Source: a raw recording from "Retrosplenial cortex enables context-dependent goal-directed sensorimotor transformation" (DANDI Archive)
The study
Thirsty head-fixed mice learn to lick for water within 1 s of a 3 ms deflection of one whisker, but only in one of two background noises, which alternate every 20 trials; licking after a 10 ms tone is always rewarded. The authors ask how context changes cortical activity flow from sensation to movement.

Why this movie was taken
It is one of many task sessions, here a calcium-insensitive control. Awake mouse PB200; left dorsal cortex through the cleared skull, widefield, no single cells. The marker is GFP (line inferred): brightness reflects blood, movement or stray light, not calcium. One grey panel shows dF/F minus each pixel's 25th percentile in the clip, black -1.7% to white +4.3%, with no haemodynamic, motion or bleaching correction. Anterior right, lateral up, midline along the bottom; the top right corner is outside the brain and can flicker. 200 frames, 0 to 29.85 s, 15 raw frames averaged each (about 0.15 s), lightly smoothed. Pixels 27.8 µm, enlarged 2x. Events: 2.9 s whisker deflection, brown noise (whisker rewarded), first lick ~4.0 s, water; 10.5 s no-stimulus trial, no lick response; 20.2 s whisker deflection, no lick response; 28.4 s tone, pink noise (whisker not rewarded), first lick ~29.2 s, water. Other movements are not listed. Approximate atlas positions (x from left, y from top, %): whisker S1 (36,42), whisker M1/M2 (70,81), tongue/jaw M1 (74,52), retrosplenial (43,90).

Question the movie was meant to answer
Without a calcium signal, does brightness change during the clip, where and when, and does any change relate to the listed stimuli or licks?

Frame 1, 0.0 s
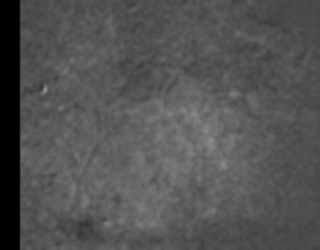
The left dorsal cortex of an awake, thirsty mouse is in its pre-stimulus state, 2.9 s before the first whisker deflection. In this task, whisker input normally reaches barrel cortex (whisker S1) through the brainstem and thalamus, spreads within tens of milliseconds to whisker motor cortex, and, when the mouse chooses to lick, is followed by activity in tongue/jaw motor cortex. The noise context should determine whether sensation leads to movement.

Here the cells carry GFP, which does not report calcium, so spiking should be nearly invisible. What remains is mostly blood: haemoglobin absorbs both excitation and emitted light, so when active neurons dilate local arterioles, the tissue should dim over a second or more. Brain movement can also shift vessel edges, and flavoprotein autofluorescence may contribute weakly.

The cortex is not perfectly flat even now. Parietal and frontal tissue anterior and medial to whisker S1 sits slightly above its low-percentile baseline, by roughly 1%, probably reflecting somewhat lower blood volume than at other moments. Branching vessels stand out posteriorly, and paired light and dark edges lateral to whisker S1 suggest slight tissue displacement or a change in vessel calibre. No focus marks whisker S1 or tongue/jaw M1.

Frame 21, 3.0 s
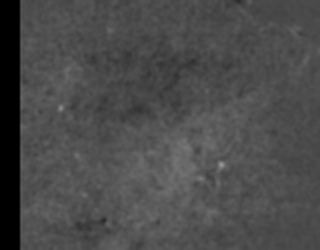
Before the whisker moves, the cortex is already fluctuating. Retrosplenial and medial parietal tissue dims by about 1.1 s, partly recovers at 1.5 s, dims again at 2.0 s and has brightened by 3.0 s. Branching vessels darken with the tissue at 1.1 s, as expected if more blood is absorbing light. However, reversals within half a second are fast for arteriole dilation. The paired vessel edges lateral to whisker S1 also vanish and return at 1.5 s much as at 0 s, suggesting that the brain shifts and comes back, probably with a posture or breathing movement. Blood volume and motion are therefore mixed here.

At 3.0 s, about 0.1 s after the deflection, a broad patch over and lateral to whisker S1 is darker. Spiking there cannot brighten GFP, and sensory-evoked dilation usually takes about half a second to begin. The patch extends a lateral dimness present before the stimulus, so it is probably ongoing fluctuation; its timing alone does not make it a whisker response.

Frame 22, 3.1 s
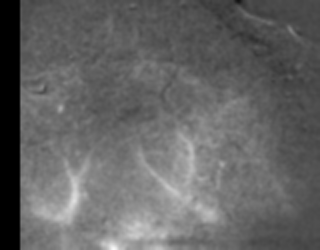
The veins and medial cortex brighten abruptly within one 0.15 s step, about 0.25 s after the whisker deflection and 0.9 s before the first lick. A forked vessel posteriorly and two converging branches over medial parietal cortex rise by roughly 2-3%, along with patches at the midline over retrosplenial cortex, while surrounding medial tissue rises less. Their convergence toward the midline suggests veins draining to the sagittal sinus.

Calcium cannot explain this, and arteriole dilation would be slower and darken the tissue. Brighter vessels imply less absorbing blood in the light path, so the veins are probably squeezed or the brain displaced as the mouse moves. Paired edges posterolaterally and a sharp line along the anterolateral brain border support a shift. The deflection may have provoked a startle or body movement, but one trial cannot separate that from spontaneous movement.

Whisker S1 shows no matching focus; its earlier dark patch partly lifts, which weakens any reading of it as a sensory response.

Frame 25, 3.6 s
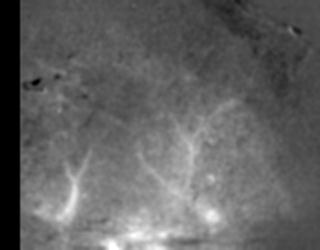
The medial veins stay bright for the half second leading up to the first lick, so this is a held state rather than a brief twitch. The forked posterior vein remains bright throughout, while over medial parietal cortex an anterolateral branch becomes clear by 3.6 s, joining the brighter trunk. Midline patches over retrosplenial cortex also strengthen. Less absorbing blood in these veins, or a sustained displacement, could explain this; a change in venous oxygenation might contribute.

Tissue movement is still superimposed. Posterolateral vessel edges turn sharply dark at 3.3 s, nearby tissue dims until 3.5 s and then partly recovers, and the dark anterolateral border follows a similar course. The forked vein's lateral limb also lengthens and then shortens, too fast for vessel growth or ordinary dilation. The mouse is probably moving or bracing before it licks.

By now, 0.7 s after the deflection, sensory dilation could have begun, but whisker S1 shows no new focal dimming, and tongue/jaw M1 no separate focus.

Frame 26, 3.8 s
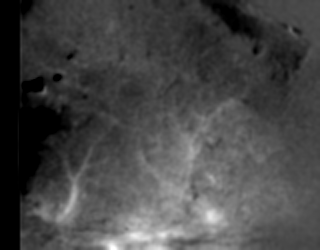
The mouse is probably starting the movement that ends in its first lick: about 0.2 s before lick contact, the posterior margin of the cortex, roughly over visual areas, darkens below the display floor within one 0.15 s step. Neither arteriole dilation nor GFP in neurons changes this fast with such an abrupt, ragged border. Brain or skin movement, fluid at the window edge, or a shadow from the ear or body is more likely, and these frames cannot choose between them.

The same step deepens the dark vessel edges posterolaterally and the anterolateral border, so one movement probably affects several margins of the preparation. Most of the cortex dims with it, by about 0.7-0.8% over whisker S1 as well as limb and parietal cortex, while the midline patches and forked vein stay brighter than their surroundings. The vein's lateral limb can now be followed to a faint vessel toward whisker S1, another sign of shifting contrast rather than growth.

Because the drop is shared, neither whisker S1 nor tongue/jaw M1 shows a distinct focus, and this pre-lick change does not follow the sensory-to-motor route.

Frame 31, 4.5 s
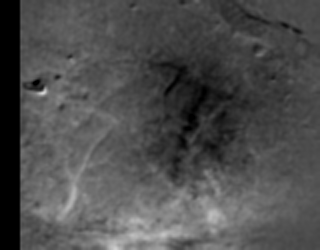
The cortex is now probably sending extra blood to a region between whisker S1 and the motor areas: by position, tongue/jaw S1 and the adjoining limb sensorimotor cortex. Thin vessels there darken from 3.9 s, and the tissue between them dims steadily, by about 0.2-0.3% every 0.15 s, until 4.5 s. The dark branching lines look like arteries, while a neighbouring vein stays relatively bright. Arterioles dilating after the movement that began around 3.1 s would add absorbing blood with about this delay, so GFP would dim without any calcium signal. The dimming starts around the first lick (4.0 s), probably too early to be caused mainly by licking, although tongue and jaw movement before contact could contribute, and its centre is neither whisker S1 nor tongue/jaw M1.

Whisker S1 goes the other way, recovering from about -0.6% at 3.9 s to +0.3% at 4.5 s together with posterior cortex. Movement still contributes to that recovery: the posterior darkness spreads at 3.9 s, retreats, and vanishes by 4.3 s as the anterolateral border also lightens, which favours a shadow or displacement over blood. The dark territory keeps deepening while these signs ease, so motion alone does not explain it. The medial brightening also fades, though the forked vein remains visible.

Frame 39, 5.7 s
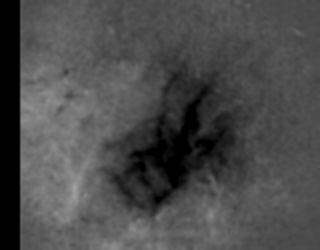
The cortex's blood response is probably growing along its arterial branches. The dark trunk in limb sensorimotor cortex and tongue/jaw S1 weakens briefly at 4.7-4.8 s, then thickens and falls below the display floor. From about 5.0 s new branches darken posteriorly and medially, and by 5.7 s they reach parietal cortex, by position probably including hindlimb and trunk S1, while the lateral end of the dark territory starts to recover. Dilation carried along arteriole walls could move this way, or neighbouring body areas could recruit blood in turn. The change spreads at roughly 1-2 mm/s, far too fast for spreading depolarization. The sharp medial edge may mark an arterial territory, though a fluid or optical boundary is not excluded.

Meanwhile the cortex beside it brightens: whisker S1 and posterior cortex rise together to about +1.4% over whisker S1 at 4.8 s, 1.9 s after the deflection, then decline. Without a calcium signal, blood shifting out of this tissue, arterioles narrowing there, or displacement could explain the rise; it is broad, so it is no barrel response.

The displacement signs fade by 5.7 s while the dimming deepens, so motion is a poorer explanation for it. Licking may now contribute, 1.7 s after first contact, but body movement is equally plausible. Tongue/jaw M1, on the anterior fringe, dims by nearly 1%.

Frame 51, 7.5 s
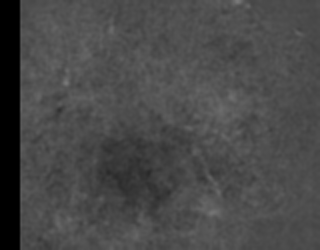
The cortex's blood response probably peaks in two steps, first in limb sensorimotor cortex at about 5.3 s and then in parietal cortex at 6.2-6.8 s, and then relaxes. Its arteries lead: the lateral trunk thins by 6.0 s, while tissue between the posteromedial branches fills in until parietal cortex is almost uniformly dark at 6.3 s. It stays near the display floor until 6.8 s. The trunk is nearly gone by 6.9 s, the remaining branches lose their outlines by 7.2 s, and only a faint, diffuse dimness remains over parietal cortex at 7.5 s. Arterioles returning to resting calibre before capillary blood clears would give this order.

The rise and fall over about 3-4 s fits haemodynamics and excludes spreading depolarization, whose effects last far longer. It does not fully exclude fluid or motion, especially given the sharp medial edge.

Whisker S1 and posterior cortex lose their brightening and settle at or slightly below baseline by 6.6 s, and the forked vein fades, so that change was transient too. Recovery follows the whisker and lick events without identifying which mattered; whisker S1 and tongue/jaw M1 never become the centre of the dimming.

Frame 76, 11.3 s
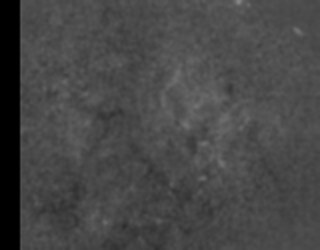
The cortex completes its recovery and returns to spontaneous fluctuation, now including whisker S1. Parietal dimness clears by 8.1 s, so the large response was transient. At 9.3 s tissue over and around whisker S1 dims, although no deflection has occurred since 2.9 s. Most of the dorsal cortex is roughly 0.5-1% brighter at 10.1 s; the area outside the brain stays steady, arguing against a lamp change. Changing blood volume probably explains these diffuse swings, perhaps driven by self-generated whisking or changing arousal, which the frames cannot show. They are faster than classic vasomotion (about 0.1 Hz), so breathing or brain movement may contribute.

The mouse then probably makes a small movement around the start of the 10.5 s no-stimulus trial. At 10.4-10.5 s the forked posterior vein, the medial parietal branches and the midline faintly brighten, with sharp vessel edges posterolaterally and along the anterolateral border; all are gone by 10.7 s. This resembles the venous brightening after the first deflection at perhaps a fifth of its strength, and no dark territory follows.

Whisker S1 is dim again at 10.7 s and partly recovers by 11.3 s, leaving a short dark vessel, probably a small artery. This resembles the dimming before the no-stimulus trial, so dimming at barrel cortex alone cannot identify a whisker-evoked event.

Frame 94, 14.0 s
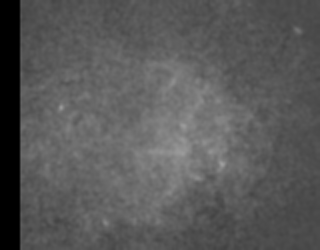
The cortex is probably losing blood volume as its arterioles narrow, so less haemoglobin absorbs the GFP light. First, whisker S1 and neighbouring tissue dim again at 11.7-12.2 s, another spontaneous swing. Limb sensorimotor cortex then brightens from 12.2 s, parietal cortex joins by 13.1 s, and by 14.0 s most of the hemisphere, whisker S1 included, is roughly 1% brighter. The tissue outside the brain hardly changes, which argues against a lamp drift.

The earliest brightening lies in the territory that dimmed most after 4 s, so these arteries probably swing in both directions. A thin bright line there at 14.0 s may be a narrowed artery. The slow build over about 2 s fits vessel tone, but a brief brain movement is superimposed: the posterior forked vessel turns dark at 13.1 s, becomes a paired dark and light edge at 13.2 s, is bright at 13.4 s and fades by 13.5 s, while matching edges appear along the anterolateral border. A vessel cannot dilate and narrow that quickly, so this is displacement.

No stimulus or listed lick precedes either change, so neither is needed to produce a hemisphere-wide rise or a vessel that flickers.

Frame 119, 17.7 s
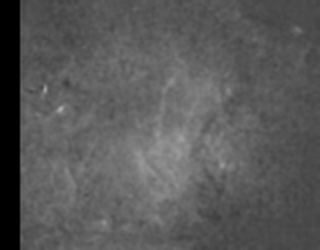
The cortex's blood volume is fluctuating region by region, with no listed stimulus or lick. The hemisphere-wide brightening at 14.0 s partly collapses by 14.6 s, rebounds at 15.2 s and fades again by 15.9 s. Parietal and neighbouring limb cortex, however, stay brighter than their surroundings throughout, so arterioles there are probably still relatively constricted.

Whisker S1 and adjoining tissue dim again, with a dark patch just anterolateral to it at 17.1 s, then brighten by 17.7 s. Medial frontal cortex, close to whisker M1/M2, stays darker from 15.2 s, probably holding more blood. Both whisker areas can therefore dim spontaneously, so dimming in either is not evidence of sensory-to-motor flow.

A thin bright vessel anterior to whisker S1 recurs at 15.2 and 16.5 s and is longest at 17.7 s, consistent with a narrowed artery. But paired light and dark edges also appear in parietal and posterolateral cortex at 17.7 s, so a small brain shift probably contributes to this last brightening.

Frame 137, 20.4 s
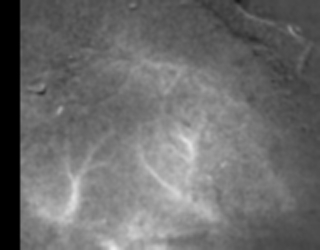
The brain and its veins are probably being displaced or squeezed again, as the mouse moves around the second whisker deflection. The forked posterior vein, the converging medial parietal branches and the midline patches begin to brighten by 20.3 s, within about 0.2 s of the 20.2 s stimulus, and are strong at 20.4 s. The dark anterolateral border returns too, as expected from movement. The pattern closely repeats the one at 3.1 s, so a stimulus-linked startle or body movement is plausible. Since this deflection draws no lick response, the earlier brightening need not have been lick preparation.

The stimulus is not essential, however. At 17.9-18.0 s, with no listed event, the same veins and midline brighten in nearly the same pattern at roughly half the strength, the anterolateral border shows faint edges, and both fade over the next few tenths of a second. The mouse probably moved spontaneously. Neither posterior darkening nor arterial dimming follows, so this weaker movement did not call up the full sequence. Diffuse brightening continues to 18.6 s, collapses by 19.1 s and stays low posteriorly until 20.0 s.

Whisker S1 stays darker than its surroundings at 20.4 s. The sharpest gains follow veins and the midline, so a rapid rise after a whisker stimulus can occur without calcium and could mimic sensory activation.

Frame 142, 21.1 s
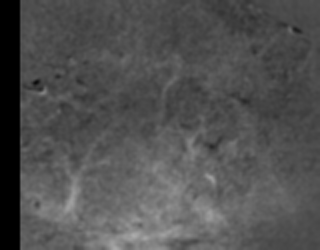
The mouse's movement probably peaks and eases within about 0.7 s of appearing, and the brain moves back toward its resting position. The posterior margin of the cortex darkens at 20.6 s, falls below the display floor at 20.7-20.9 s and clears by 21.1 s, while the anterolateral border darkens and lightens on nearly the same course. Such fast, shared reversal fits displacement or a shadow, not arteriole dilation. The same posterior darkening preceded the first lick, but this trial has no lick response, so it is not specific to lick preparation.

The medial parietal veins stay bright until 21.0 s, then fade sharply in one step as the movement signs subside, which supports squeezing or displacement. The forked vein and midline fade less and are still bright, so the movement may not be over.

Small dark segments now emerge in limb sensorimotor cortex, where arteries darkened about 0.8 s after the first movement began. Dilation may be starting again, though shifted vessel edges could look similar. Whisker S1 is dimmer, but only as part of a wider dimming.

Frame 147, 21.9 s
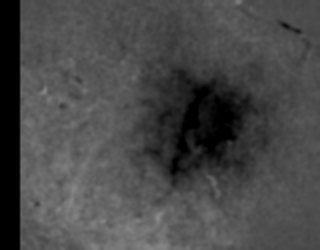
The cortex is probably sending blood into limb sensorimotor cortex and the adjoining tongue/jaw S1 again, about 1.1-1.7 s after the whisker deflection. Tissue there dims from 21.3 s, deepens sharply between 21.5 and 21.8 s, and falls below the display floor by 21.9 s along a branching trunk, probably the artery that darkened after 4 s. A neighbouring vein stays bright until 21.6 s, as expected if arterioles fill first. Place and delay closely match the first trial, but without a lick response, so licking and water are not needed. Body movement followed by dilation is the likelier cause.

The movement has a second phase: the forked vein, medial veins and midline brighten again at 21.3-21.6 s, with brief posterior darkening, before fading by 21.8 s. Part of the steepest dimming coincides with that release and is shared by the rest of the cortex, so displacement contributes.

Whisker S1 lies outside the dark territory and is slightly brighter by 21.9 s. Tongue/jaw M1, at its anterior margin, dims to about -1.2%, so a motor-area signal of this size and delay can arise without calcium.

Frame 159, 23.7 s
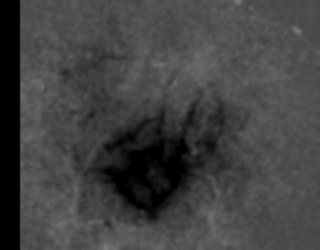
The cortex is probably passing its blood response from limb sensorimotor into parietal cortex, as in the first trial. The limb territory shrinks back to its arterial branches by 22.5 s, while fine posteromedial branches, already faint at 22.4-22.5 s, sharpen into a network by 23.1 s. Parietal tissue between them darkens only later, in one step at 23.3 s, and reaches the display floor by 23.7 s. Vessels darkening before tissue fits arteriole dilation followed by capillary filling, but whisker S1 and the medial veins drop in the same step, so release of displacement probably adds to it. A vein crossing the network stays bright until 23.1 s, then fades.

The sharp medial edge first appears as a dark branch, so it probably is a vascular boundary, making fluid less likely. The timing, about 2.2-3.5 s after the deflection, also matches the first trial, so licking and water are unnecessary here.

Whisker S1 and posterior cortex meanwhile brighten together, reaching about +1.3% over whisker S1 at 22.5 s, 2.3 s after the deflection, before falling below baseline by 23.3 s. The same rise followed the first deflection, so barrel cortex can show a repeatable, delayed post-stimulus increase without calcium, probably from blood leaving or displaced beside the dilating territory. The forked vein and midline are bright too, so renewed movement overlaps.

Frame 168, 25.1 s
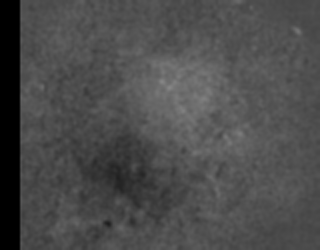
The cortex's second blood response is relaxing, probably as arterioles regain tone. The branches in limb sensorimotor cortex fade first, through 24.3 s. Parietal cortex follows: an island of tissue inside its dark network lightens by 24.0 s, the arterial branches stay sharp until about 24.3 s and blur by 24.6 s, and only a diffuse dimness remains at 25.1 s. Blood left in capillaries and small veins after the arteries narrow could explain that residue.

The recovery steepens between 24.6 and 24.9 s, and tissue between whisker S1 and motor cortex becomes brighter than its surroundings. Arterioles there have probably constricted past their resting calibre, although so quick a step may include brain displacement.

Peak and decay, about 3.5 and 5 s after the deflection, match the rewarded trial closely, so neither licking nor water is needed for the full time course. Tissue over and posterior to whisker S1 dims mildly at 24.1-24.6 s, then lifts, too late for a direct sensory response.

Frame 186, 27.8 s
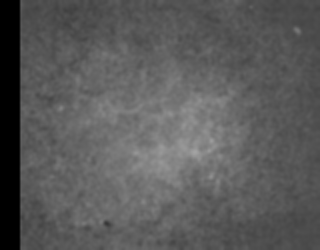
The cortex completes its second blood response and probably swings past baseline: parietal dimness is nearly gone by 25.5 s, and the brightening spreads from limb sensorimotor cortex into adjacent parietal tissue by 25.9 s. Its lateral part then fades, leaving a medial bright patch by 26.9 s. This roughly retraces the earlier dark territory, so arterioles that dilated first may also constrict first, although separate fluctuations could overlap by chance.

Lateral cortex follows a different course, dimming from 26.9 s and most clearly at 27.2-27.3 s, in a band anterolateral to whisker S1 that reaches its edge. Shifted edges at the forked vein and the anterolateral border accompany it, so a small brain movement contributes. By 27.8 s this has reversed, and whisker S1 and much of the hemisphere are brighter. A thin, curved bright vessel now crosses whisker S1, perhaps a narrowed artery.

No listed event falls in this interval, so the tone at 28.4 s will arrive on a changing, uneven baseline, and a brighter whisker S1 already precedes it.

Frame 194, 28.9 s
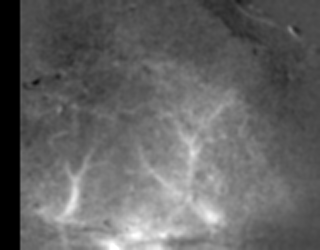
The mouse probably makes the same rapid body movement after the tone as around both whisker deflections, again squeezing or displacing the brain and its veins. At 28.5 s, about 0.1 s after the tone, only one medial parietal vein and the anterolateral border are faintly visible. By 28.7 s the forked posterior vein and one medial branch are bright, by 28.8 s both converging branches and the midline follow, and by 28.9 s the midline brightens further and the branches join. Arteriole dilation would be slower and darken GFP.

No whisker was deflected here, so the response is not specific to whisker input; a startle or arousal-linked movement is likelier. In other mice, tones trigger whisking nearly identical to spontaneous whisking, which comes with subtle whole-body twitches (PMC13326863). The strong venous brightening has followed all three stimuli, with and without licking. A half-strength version appeared without a stimulus at 17.9 s and a much fainter one at 10.4 s, so it marks movement that stimuli may trigger rather than the stimulus itself. It precedes the listed lick by at least 0.4 s, although lick preparation may overlap.

Beforehand, the hemisphere loses its brightness and posterolateral cortex dims by 28.4 s, so that dimming began before any tone effect. Neither whisker S1 nor tongue/jaw M1 forms a focus.

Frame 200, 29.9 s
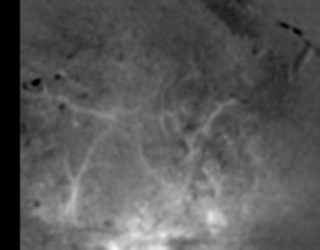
The mouse's post-tone movement probably continues through its first lick (~29.2 s), while the cortex may be starting a third blood response. The posterior margin darkens at 29.1 s, is darkest at 29.3-29.4 s and largely clears by 29.7 s, again too abruptly for arteriole dilation. Paired light and dark vessel lines anterior to whisker S1 at 29.4-29.7 s also indicate displacement. The forked vein stays bright, and its lateral limb becomes traceable to a brightening vessel near whisker S1, through changing contrast rather than growth.

Small dark patches appear in limb sensorimotor cortex from 29.4 s and spread around the still-bright vein by 29.9 s, 1.5 s after the tone. At the same time whisker S1 brightens, from about 0.2% to 0.9%. Place and delay of both changes resemble the whisker trials, so arteriole dilation is likely, but the clip ends before the dimming can develop.

Brightness therefore changes without calcium, both spontaneously and in a full sequence seen only after stimuli in this clip, with or without licking. Its venous first step also occurs weakly without a stimulus. Whisker S1 brightens late and as part of a wider area, and neither it nor tongue/jaw M1 shows a distinct focus.

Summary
In this control mouse, GFP reports how much light gets through blood and how the brain sits under the skull, not spiking. At rest, the cortex fluctuates by about 1%, probably from changing arteriole tone plus some movement; most of the hemisphere brightens at 10.1 and 14.0 s without a stimulus. After the deflections at 2.9 and 20.2 s and the tone at 28.4 s, medial veins and the midline brighten by 2-3% within about 0.4 s, and the posterior and anterolateral margins darken soon after. The mouse has probably moved, squeezing or displacing the brain and its veins. The venous step also occurs at about half strength at 17.9 s, and faintly at 10.4 s, with no stimulus.

A slower dimming follows both deflections. Arteries in limb sensorimotor cortex and adjoining tongue/jaw S1 darken first (3.9-4.5 s; 21.3-21.9 s), then parietal branches and the tissue between them (5.0-6.8 s; 22.4-24.3 s), with recovery by about 8.1 and 25.5 s. Vessels leading tissue fits arteriole dilation followed by capillary filling. Beside this territory, whisker S1 and posterior cortex brighten, by about 1.4% at 4.8 s and 1.3% at 22.5 s. A third response may be starting at 29.4-29.9 s, when the clip ends.

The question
Largely answered. Brightness clearly changes without a calcium signal: in veins and midline (3.1, 17.9, 20.4, 28.7-29.9 s), limb sensorimotor cortex and tongue/jaw S1 (4.5, 21.9 s), parietal cortex (6.3, 23.7 s) and, upward, whisker S1 (4.8, 22.5 s). The full fast sequence follows all three stimuli and precedes both listed licks, and the dimming recurs at 20.2 s without a lick response, so licking and water are not required. Its venous step can occur spontaneously, so movement, which stimuli may trigger, is the likelier driver. In another session of this mouse, a tone and a whisker deflection that led to licks gave venous brightening and later dimming, while a deflection without a lick response gave neither. A calcium-reporting mouse, by contrast, showed a compact whisker S1 spot within about 0.25 s of deflection. No such focus appears here at whisker S1 or tongue/jaw M1, although tongue/jaw M1 dims by about 1% in the wider response. Three stimuli in one clip, with other movements unlisted, cannot separate stimulus from movement, test context, or fully separate blood from displacement.

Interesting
1. Medial veins brighten before arteries darken. In other mice, locomotion quickly lowers haemoglobin in large draining and meningeal veins before cortical arteries fill (PMC11931294), which would brighten GFP as here. The repeated order is clear; venous narrowing against brain shift is not settled. Test with body video, muscle recordings, two-wavelength reflectance and two-photon imaging of vein diameter.

2. Dimming passes from limb sensorimotor to parietal cortex twice, at roughly 1-2 mm/s, and stops at a sharp medial edge that is a dark branch by 23.1 s. In the second trial parietal tissue waits more than a second, then darkens almost together. Dilation conducted along arteries in awake mice travels at about 4 mm/s (PMC12337775), so one travelling wave fits poorly; limb and then hindlimb or trunk areas may recruit blood in turn. I am fairly confident of the route, less of the cause. Test by mapping arteries and measuring their diameters alongside calcium.

3. Whisker S1 brightens about 2 s after both deflections, with posterior cortex, while the neighbouring territory dims. Uncorrected, this could pass for a late barrel-cortex response. Blood drawn aside, local arteriole narrowing or displacement are all possible. Test with haemoglobin reflectance and trials aligned to movement instead of stimulus.

4. Tissue that dimmed becomes brighter than its surroundings at 25.1-26.9 s, and much the same territory brightens first in the spontaneous rise at 12.2-14.0 s. Its arterioles may constrict past rest after dilation. Confidence is low, since fluctuations could coincide. Test by averaging many trials, with pupil and breathing recorded.

